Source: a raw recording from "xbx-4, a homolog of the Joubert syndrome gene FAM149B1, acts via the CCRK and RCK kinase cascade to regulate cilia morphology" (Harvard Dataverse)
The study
The authors study XBX-4, the worm homolog of the Joubert syndrome protein FAM149B1, in sensory cilia. The archive holds GFP time-lapses of amphid, phasmid and AWA cilia in wild type and dyf-18 mutants, with kymographs and particle velocity measurements. DYF-18 is the worm's CCRK kinase.

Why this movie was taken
It is one of several AWA recordings, made to compare XBX-4::GFP in mutant and wild-type cilia. All recordings were deposited, including ones filed as not moving or discarded; which group this one belongs to is not stated. It shows the head of a live dyf-18(ok200) mutant. Grey is XBX-4::GFP, expressed from a gpa-4-derived AWA promoter (promoter and tag order inferred from the file name). Dendrites and tissue autofluorescence may also appear; no structure is labelled. One panel, one channel (488 nm), single plane, so anything leaving focus is lost. 512 x 512 px, 0.133 µm per pixel; 205 frames, 0.301 s apart, 0 to 61.4 s. No stimulus is recorded; age, immobilisation and orientation are unknown. Lightly smoothed, fixed contrast with gamma 0.54 (bright spots may clip), no bleach correction. Probably motion-aligned: shifting black edges and whole-image jumps or rotations can be artefacts.

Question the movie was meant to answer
Where is XBX-4::GFP in the AWA cilia of a dyf-18 mutant, and does any of the signal change position along them over about a minute?

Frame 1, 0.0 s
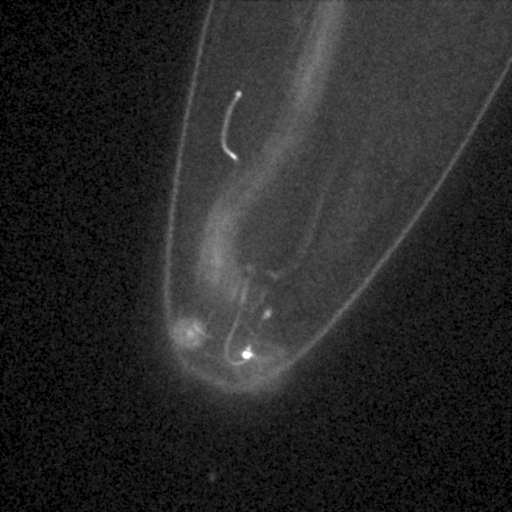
The system is the pair of AWA olfactory neurons in a living worm's head. Each AWA neuron sends a dendrite toward the nose and ends in a cilium, normally finely branched, whose membrane carries odour receptors such as ODR-10. From other work, kinesin-driven intraflagellar transport moves cargo from the ciliary base toward the tip and dynein returns it; DYF-18, with the related kinase DYF-5, helps control this traffic and cilium length. This animal lacks normal DYF-18, so the movie asks where XBX-4 settles without that kinase and whether any of it still travels.

XBX-4::GFP is unevenly distributed at the start. The best-isolated candidate cilium, set back from the nose, is a curved, unbranched-looking rod about 9-10 µm long, labelled throughout but brightest at its two ends; its posterior knob is probably the base. Nearer the nose, a fainter hooked process meets an intense spot, which could be protein accumulated at a ciliary base or tip, or a bright non-ciliary deposit; clipping hides its true intensity. Branches could be out of focus in this single plane. The broad axial band is probably pharyngeal autofluorescence, and the body outline cuticle. One frame gives position only; whether XBX-4 moves is still open.

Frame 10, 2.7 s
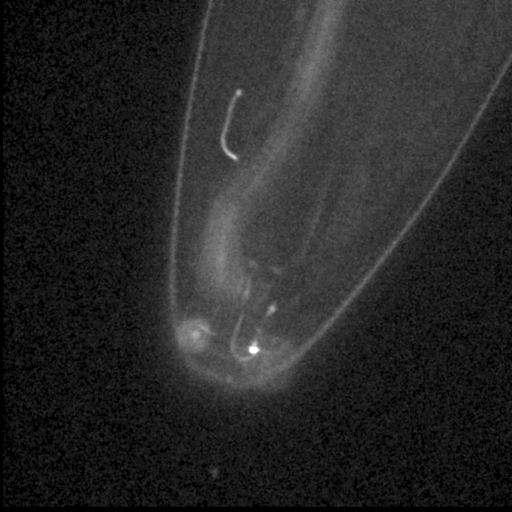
The nose and its contents move by about 1 µm relative to the rod-shaped candidate cilium, so this interval shows tissue moving rather than clear XBX-4 transport. The intense spot, its hooked process and the adjacent round structure shift together while the rod stays nearly fixed, probably because alignment follows the rod. The worm is therefore probably bending its head slightly, although muscle activity is not imaged directly.

XBX-4 still labels the whole rod. Its ends dim and its curve alters slightly, but no discrete particle can be followed along it. The hook's upper part becomes interrupted, a dendrite-like trace loses its near-nose end, and faint beads appear above the intense spot; a small tilt through the focal plane explains these changes more simply than protein redistribution.

A caution on the first note: the rod lies roughly 30 µm behind the nose, farther back than amphid cilia usually lie, so its identity as a cilium and its base-to-tip polarity remain uncertain.

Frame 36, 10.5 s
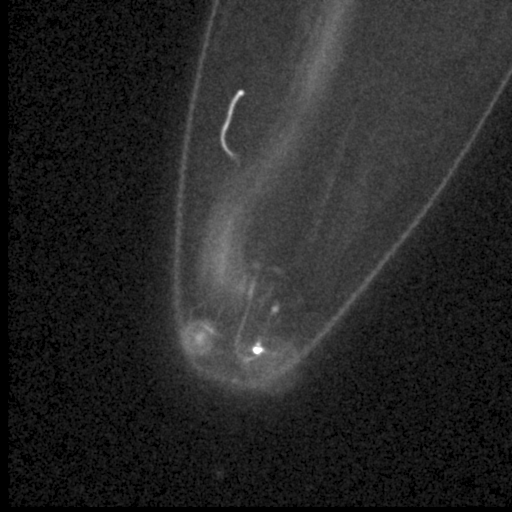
The head is probably still tilting or rolling slowly, so XBX-4 seems to move along the rod without clear evidence of transport. The rod's nose-facing end holds its brightness until about 5 s. The whole rod then brightens within about a second, from 6.3 to 7.5 s, both halves together; that is too sudden and too even for delivery from one end and fits a change of focal plane. Afterwards the nose-facing end fades while the posterior half stays bright and takes on a slight S-bend. Intraflagellar transport, typically about 1 µm/s, could cross this distance in the available time, but no discrete peak travels along the rod. The dendrite-like trace also loses its near-nose part and becomes visible farther back, and the hook's lower bend fades as its upper shaft becomes continuous. Such a shared shift across separate structures again favours focus.

The hook now reads as one fine process about 12 µm long. Its place in the nose makes it a more plausible AWA cilium than the rod, though this remains a guess. The intense spot stays beside its bend, with no visible release of XBX-4.

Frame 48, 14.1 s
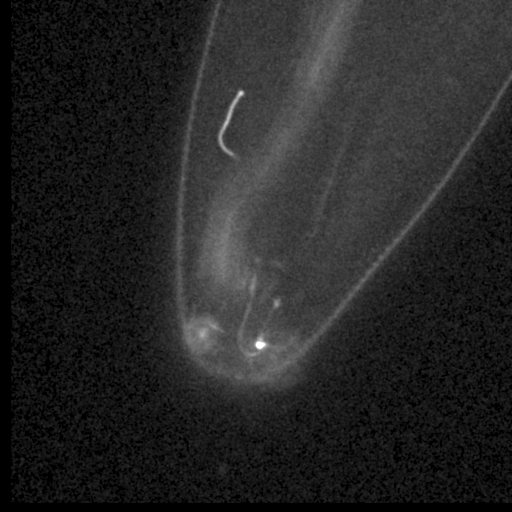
XBX-4 stays where it was in the nose while the tissue around it shifts. The faint bead behind the intense spot remains about 6 µm from it, although a typical intraflagellar transport particle would travel 2-4 µm in this time, so the bead is more likely a fixed deposit or varicosity than moving cargo. A thin process now links bead and spot more clearly, and the hook's bend is again visible curling beneath the spot. The spot could therefore sit at a ciliary base or tip, or within one process that doubles back; long or bent cilia are plausible without DYF-18, but this plane cannot separate those options.

The rod bends more sharply at its nose-facing end, with no particle moving along it, so it is probably being flexed or tilted by tissue. The nose and cuticle seem to shift about 0.6 µm, but they do so together with the alignment border. Against the still speck outside the worm the nose barely moves, while the rod slides about 0.8 µm toward it. Deeper tissue therefore probably slides forward here, without a further head bend.

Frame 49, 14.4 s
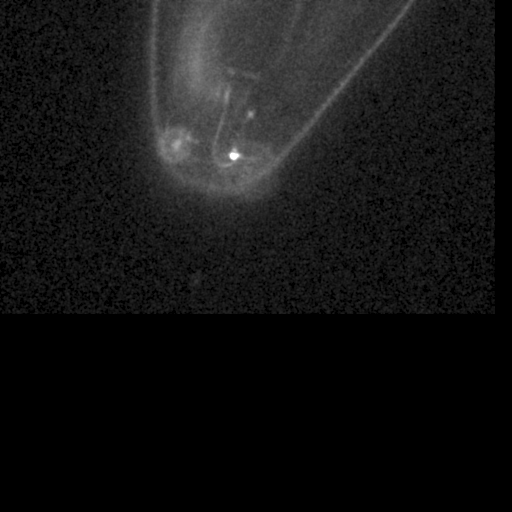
XBX-4 has not visibly relocated in this interval. The head's apparent 25 µm leap in 0.3 s is the alignment losing the rod and probably locking onto the hook instead: the hook now lies almost where the rod was and has a similar length and curve. The nose, spot, hook, bead and even a speck outside the worm shift together with the image border. That speed, over 80 µm/s, is also far beyond ciliary motors.

Within the nose, the bead still lies about 6 µm behind the spot, and the hook keeps its bend beneath it. The bead looks more compact, the round structure's internal streak changes, and a transverse process about 4 µm long shows more clearly behind the hook. One frame cannot separate a small focal shift from flicker, and 0.3 s is too short to show cargo movement.

The rod now falls outside the view, so its absence says nothing about XBX-4 loss; only the nose structures can be followed here.

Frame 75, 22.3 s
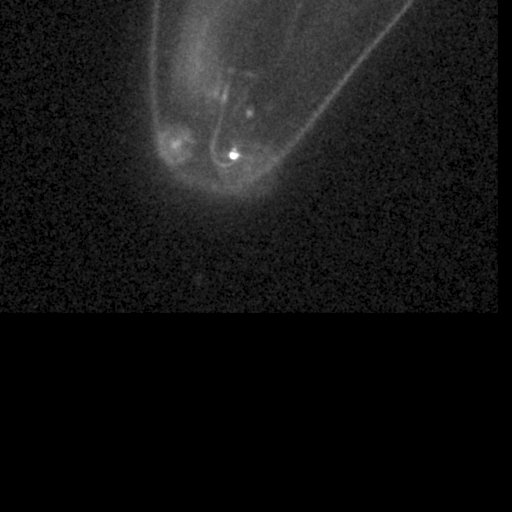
XBX-4 is probably being carried slowly along the hook. A faint peak, roughly a third brighter than the shaft around it, starts on the upper shaft just below its bright segment and moves noseward about 4 µm in these 8 s, at about 0.5 µm/s, reaching the start of the bend. The nose hardly moves meanwhile, so bending or sliding tissue does not explain it. A steady, one-way run at this speed fits intraflagellar transport, on the slow side of the usual range, and makes the hook a good candidate AWA cilium. Its polarity is not marked: the run is outward if the upper shaft is proximal and the spot distal, which in another dyf-18 recording is how XBX-4 moves from a bright base around a similar hooked cilium.

Elsewhere XBX-4 is held in place. The bead remains about 6 µm behind the intense spot, although cargo at 0.5-1 µm/s could have covered most of that gap, so a fixed deposit or varicosity is likely. The bright upper shaft segment also stays put. The hook now shows as a nearly unbroken line curling beneath the spot to its edge, which favours the two meeting.

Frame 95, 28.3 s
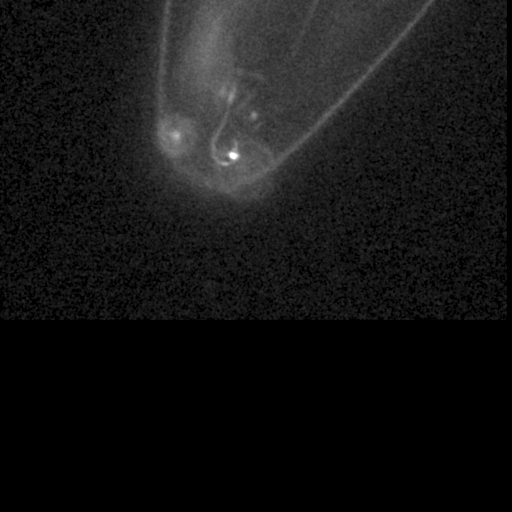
XBX-4 continues along the hook while the worm's nose makes a large swing. The slow peak goes round the bend at about 0.55 µm/s and stands out more strongly there, ending a little over 1 µm from the intense spot. Its pace does not follow the swing, which starts, stops and begins to reverse during the same seconds, so transport explains it better than tilt.

Against the still speck outside the worm, the nose interior moves about 2.2 µm back and sideways, mostly between 22.6 and 25 s, holds until about 27 s and then starts to return; the alignment, following the hook, hides this. The line from spot to bead turns about 8° and the line to the round structure about 12°, while the cuticle turns only 3-5°. Deeper tissue therefore shifts more than the body wall, bending the hook's shaft into a clearer S. Muscle contraction is a likely cause but is not imaged.

The bead stays about 6 µm from the spot. A stub of XBX-4 signal 1.5-2 µm long comes into view behind the spot over the first few seconds, then persists, still attached. Growth that fast is unlikely and no separate particle leaves, so tilt into focus explains it best.

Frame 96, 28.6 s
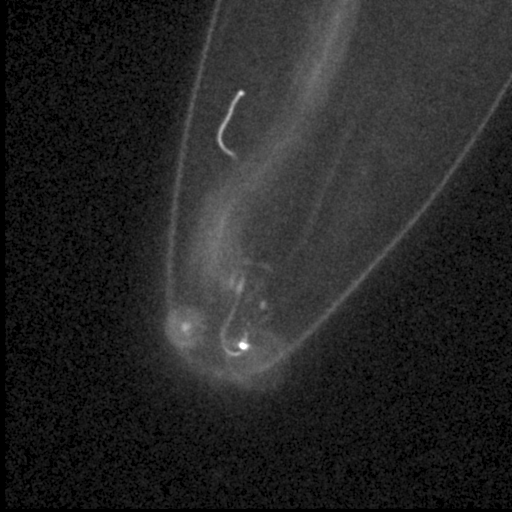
XBX-4 shows no measurable movement in this single step, which is too short to follow the slow peak in the hook's bend. The head's apparent 25 µm leap carries the spot, cuticle and image border together, so the alignment has jumped from the hook back to the rod. Within the nose, the bead stays about 6 µm behind the spot, the stub remains attached and the hook keeps its S-shaped shaft and bright bend.

The rod is visible again after about 14 s outside the view, confirming that it never lost XBX-4. It is still about 10 µm long, labelled throughout, with a compact bright knob at its posterior end and a curl at its nose-facing end. XBX-4 there is therefore largely retained, although unseen transport or exchange during the gap cannot be excluded. The curl probably reflects flexing or tilt rather than growth. The rod's likeness to the hook, enough to confuse the alignment, does not establish that they are paired AWA cilia.

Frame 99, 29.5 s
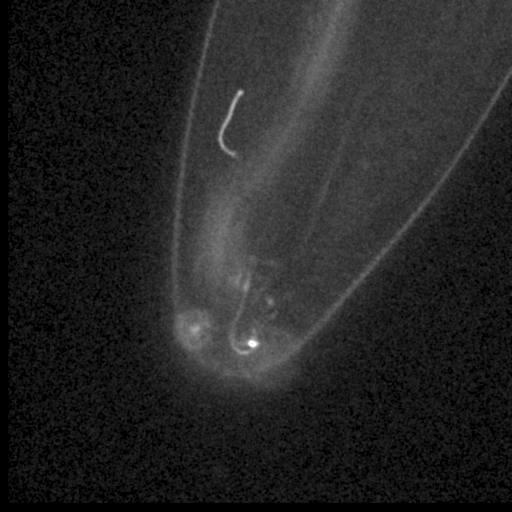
The worm's nose is swinging back toward its earlier pose, while the slow XBX-4 peak in the hook reaches the end of the bend, a little over 1 µm from the intense spot, and begins to fade into the brighter label there. The protein could be delivered to the spot, but the spot's glare hides any arrival.

Over 0.9 s the intense spot and round structure move about 1.2 µm relative to the rod, smoothly from frame to frame. Spot, bead, hook shaft and round structure turn together by about 2-4° and the head outline swings about 2° the same way. Against the still speck outside the worm, the nose moves about 1 µm and the rod about 0.8 µm, so the interior flexes as well as turning. Relaxation after a muscle contraction, or slipping in the mount, could cause this.

The bead remains about 6 µm behind the spot, and the hook and stub remain attached. A short curved trace below the bead becomes clearer as the transverse process fades, probably through tilt. The rod's posterior knob dims without a peak leaving it, so focus or flicker explains this better than export.

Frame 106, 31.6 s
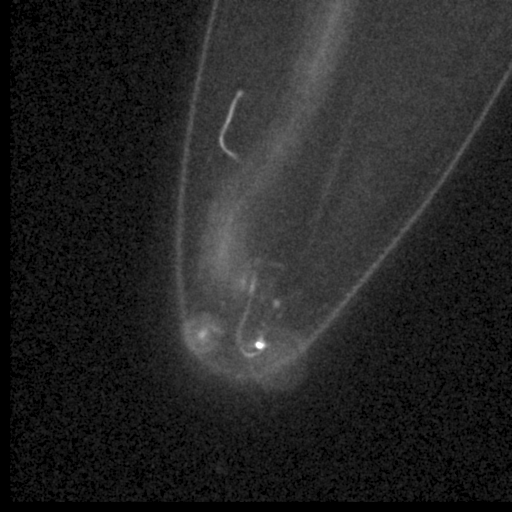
The worm's nose completes its return swing and slows to rest close to the pose it held before the excursion, within about 0.3 µm and 2°, carrying its XBX-4 label with it. The spot, bead and round structure shift about 1 µm relative to the rod, most of it within the first 1.5 s. The nose cuticle follows while the cuticle farther back barely moves, so the head probably bends behind the nose. About 0.3 µm of the shift is shared with the image border and is therefore alignment. Such a reversible excursion fits a brief contraction or a passive rebound.

The slow XBX-4 peak can no longer be separated from the label beside the intense spot, and no new one is clear. The bead remains 6 µm from the spot. The transverse process sharpens again while the curved trace below the bead fades, reversing the earlier change and strengthening the case for tilt. The stub briefly looks longer and more curved toward the bead before shortening, without releasing a particle; a process weaving through focus fits best. The rod's nose-facing end straightens slightly and its ends dim, probably through flexing or tilt rather than XBX-4 loss.

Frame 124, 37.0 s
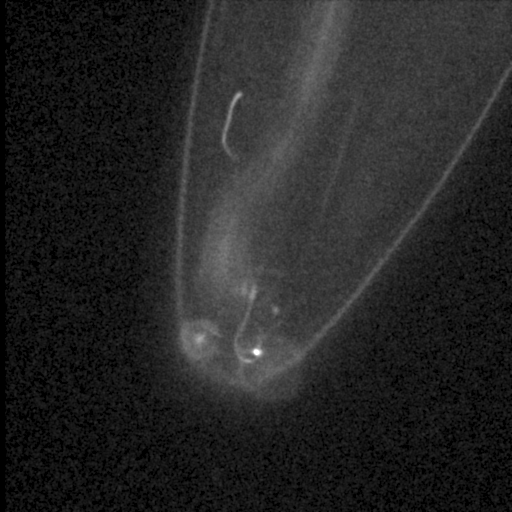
The rod's tissue probably slides or flexes backward inside a nearly still head, while XBX-4 keeps its place along the rod. The nose's swing has stopped: spot and rod hold position until about 34.3 s, then separate by about 0.7 µm over the next 2.7 s. Against the still speck outside the worm, the rod moves back about 1.3 µm and the nose at most 0.5 µm, reversing the rod's earlier slide toward the nose. Its bend opens and its nose-facing end dims with no particle leaving. At about 35.8 s the whole rod also dims within a single frame, by roughly a quarter, which is too abrupt for export and fits a focal step.

The bead stays about 6 µm from the spot for 5.4 s, again favouring a fixed site. The transverse process and the near-nose part of the dendrite-like trace fade, while the round structure gains a clearer rim and faint traces appear between spot and bead and from the hook's bend toward the nose tip. These simultaneous changes fit a new focal section; the latter trace could be a process or a cuticle edge. XBX-4 brightens near the start of the hook's bend in the last seconds, too faintly to say whether it travels.

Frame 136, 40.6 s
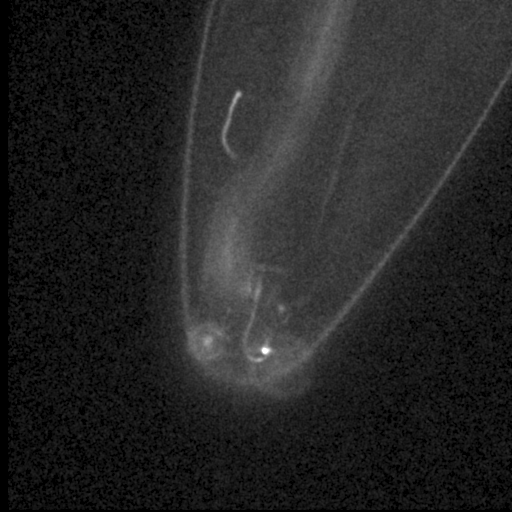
XBX-4 again probably moves along the hook: a second, shorter peak passes through the bend toward the intense spot at about 0.55 µm/s, covering roughly 2 µm. It moves in the same direction and at the same speed as the peak seen between 14 and 29 s, which favours repeated slow transport, although the bend also changes focus here and this run is less certain. No peak runs the opposite way.

The worm's nose is swinging sideways again. Relative to the rod, the intense spot shifts about 1.2 µm, gradually over the whole 3.6 s; about 0.4 µm of this is alignment and the rest tissue movement. The lines from spot to bead and from spot to round structure both turn 3-4°, so the nose interior turns nearly rigidly, without the shear of the larger swing at 22-28 s.

The bead stays about 6 µm from the spot. The stub briefly shows a longer arc near 38.8-39.4 s, then shortens without releasing a particle. The transverse process and near-nose part of the dendrite-like trace return, and the trace from the hook's bend toward the nose tip fades, which favours tilt through focus. The curved trace beside the bead is now visible with the transverse process, so the two do not simply alternate.

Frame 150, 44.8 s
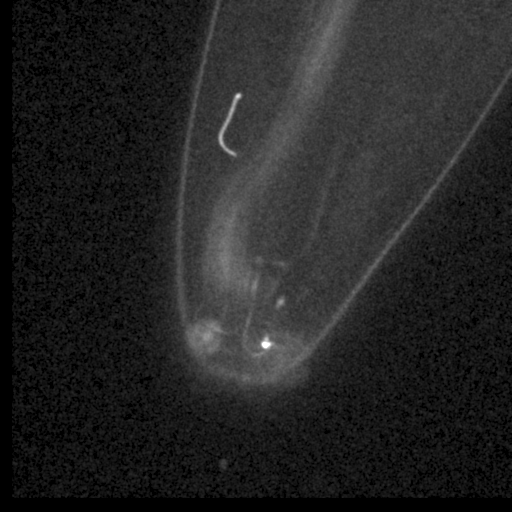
The rod's tissue is probably sliding toward the nose again, and the rod buckles as it goes, so its XBX-4 label changes shape without being transported. The rod and intense spot come about 0.8 µm closer together. Relative to the image border and a speck outside the worm, both move noseward, the rod by 1.5-2 µm and the spot by about half that. The rod's bend tightens, but its contour stays about 9 µm, so it is neither growing nor shortening. It also bent more sharply when it slid noseward at 14 s and opened when it slid back at 37 s, which strengthens a mechanical explanation.

XBX-4 brightens along the whole nose-facing limb of the rod, clearest by 43.3 s, without a travelling peak; tilt into focus fits better than delivery. In the hook, the second slow peak reaches the label beside the spot by about 41.5 s and is lost there; the bend then fades as the dendrite-like trace shows nearer the nose, probably another change of focal section. The bead stays about 6 µm from the spot, although cargo at the hook's own 0.5 µm/s could cover 2 µm.

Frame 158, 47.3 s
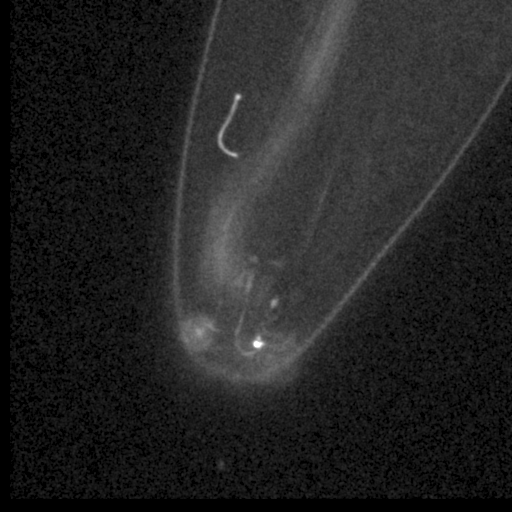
The worm's nose is turning sideways again, now in the opposite sense to the turn at 37-41 s, carrying its XBX-4-labelled processes with it, and the protein shows no clear transport along them. Relative to the rod, the intense spot moves about 1 µm, slowly until about 46 s and then faster; only about 0.3 µm of this is shared with the image border, so most is tissue movement. The lines from spot to bead and from spot to round structure both turn about 2-3°, and the nose cuticle swings with them by a similar amount. This looks like near-rigid bending, with little of the interior shear seen in the larger swing at 22-28 s.

The bead stays about 6 µm from the spot, although typical motor cargo could cover 2.5 µm. XBX-4 brightens along the hook's whole bend by 45.7 s and stays bright, without a travelling peak, while the transverse process and near-nose dendrite-like trace fade. Tilt into a new focal section therefore explains it better than delivery. The rod keeps its tight curl, and its posterior knob sharpens without visibly exchanging particles.

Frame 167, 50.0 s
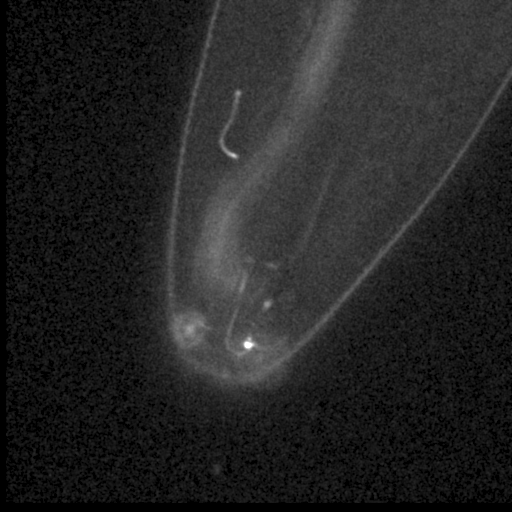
The rod's tissue is probably sliding or stretching backward again, partly unbending the rod, while XBX-4 stays distributed along it. The rod's ends separate from about 7.7 to 8.6 µm, mostly after 49 s, but its contour remains about 9.5-10 µm. Relative to the image border, the posterior knob moves back over 1 µm and the nose-facing end much less. The bend therefore opens without clear growth, as it did near 37 s. Its posterior limb dims as the nose-facing end brightens; no peak travels between them, so tilt is likelier than transfer, although slow redistribution remains possible.

The nose is still turning sideways. The spot moves about 1.3 µm, roughly half of it alignment, and the lines from spot to bead and round structure turn together by 3-4°. The bead stays about 6 µm from the spot, although motor cargo could cover 2-3 µm. The hook's bend dims as the transverse process and near-nose dendrite-like trace return, reversing the last change and again favouring focus over XBX-4 loss.

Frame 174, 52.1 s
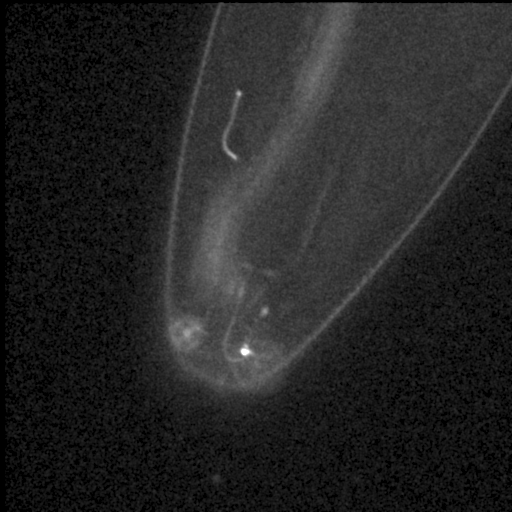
The worm's tissue is probably still sliding backward along the rod, which unbends further while XBX-4 stays spread along it. Against the image border and the speck outside the worm, the rod moves back about 1.3 µm and the spot about half as far. The rod's bend becomes shallower with little change in contour, so it is being straightened, not lengthened. The nose's turning has nearly stopped: the spot-bead line turns less than 1°, although the round structure still shifts a little, and the bead stays 6 µm from the spot.

Around 51.2-51.5 s, the dendrite-like trace extends noseward and curves toward the transverse process, then fades again. If the two are continuous, a dendrite may reach the upper hook, placing the ciliary base there and making the spot more likely distal; overlap in this plane could look the same. That polarity would make the slow XBX-4 runs along the hook toward the spot outward ones. The upper shaft briefly looks doubled and fine traces reappear near the nose tip, probably through tilt. No XBX-4 peak travels clearly along any process, although at 0.5 µm/s only about 1 µm would be covered in these 2 s.

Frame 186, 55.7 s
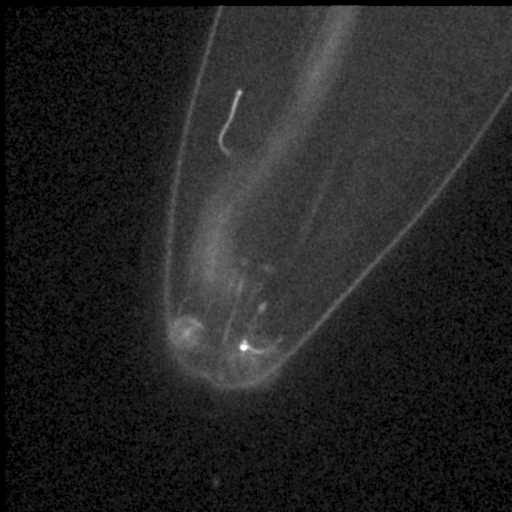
XBX-4 is seen in a longer process leaving the intense spot, probably because the nose tissue tilts this process into focus. An arc about 5-6 µm long, on the side away from the hook and curving up toward the nearby body wall, is faint by 53.3 s and nearly complete by 54.5 s. Growth would need several µm/s, far beyond ciliary extension, and no particle leads it. The hook's bend fades meanwhile, and its shaft looks straighter, fitting a new focal section. Relative to the image border and the outside speck, the spot moves back about 1 µm and the nose outline moves with it, so the whole nose probably draws back here, with little shear between interior and body wall.

The earlier stub was probably this arc's root. With arc, hook and a faint link toward the bead converging there, the spot looks less like an isolated deposit than like a tip, kink or branch point where XBX-4 gathers; overlap remains possible. Because the slow peaks in the hook ran toward the spot, a distal site on that process still fits, and the arc could be its continuation or a neighbour.

The bead stays 6 µm away, and the rod's nose-facing end fades without a travelling peak.

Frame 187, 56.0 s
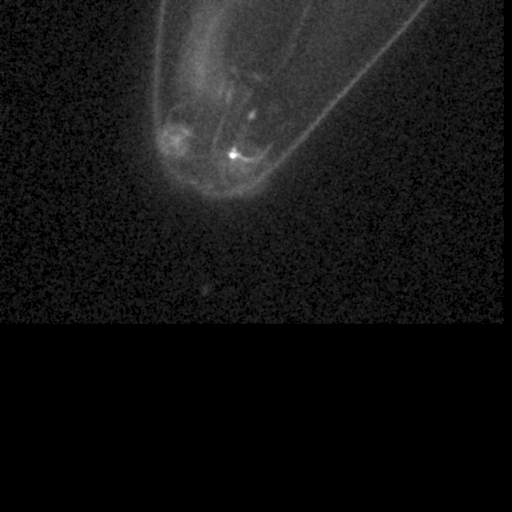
XBX-4 keeps its place in the nose during this step. The head's apparent 25 µm leap carries the intense spot, bead, round structure and the speck outside the worm together with the image border, so the alignment has again probably mistaken the hook for the rod. The hook's shaft now lies almost where the rod was, and the rod is outside the view, so its absence says nothing about XBX-4 loss.

The bead still lies about 6 µm behind the spot, and the arc stays attached with its far end clearer. At 0.3 s, though, motor cargo would move only about 0.3 µm, so this barely tests transport. The dendrite-like trace sharpens and extends noseward by several micrometres, almost to the transverse process, as it did near 51 s. That is far too fast for growth, so a small tilt into focus probably reveals it. Its repeated appearance modestly favours the two being continuous, but overlap remains possible.

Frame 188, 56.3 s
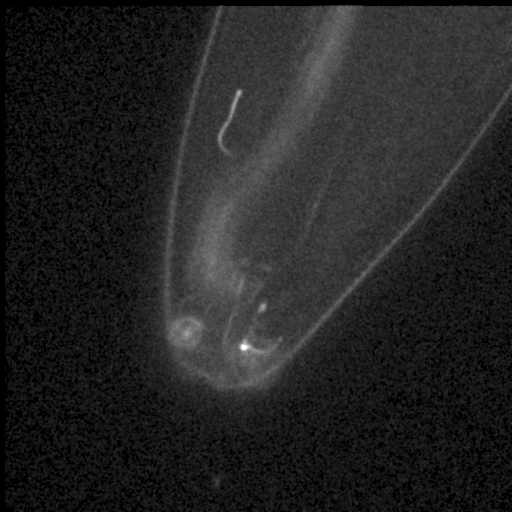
XBX-4 has kept its place in both sets of processes. The apparent 25 µm leap carries the intense spot, bead and outside speck together with the image border, so the alignment has returned to the rod. The rod is still about 9-9.5 µm long, with its posterior knob and a dim curl at the nose-facing end. Its XBX-4 was therefore not lost while out of view, and the visible curl makes tilt a likelier cause than export for the fading at 55.7 s.

The nose interior probably tilts slightly through focus. The round structure changes from an irregular patch to a rim about 4 µm across with a central dot, the dendrite-like trace loses its near-nose part, and the hook's bend fades. The bead, still about 6 µm from the spot, now joins it by a faint dotted line. Those dots could be varicosities or noise along a thin process; one 0.3 s step cannot show whether they move. The arc stays attached, although its far end dims slightly.

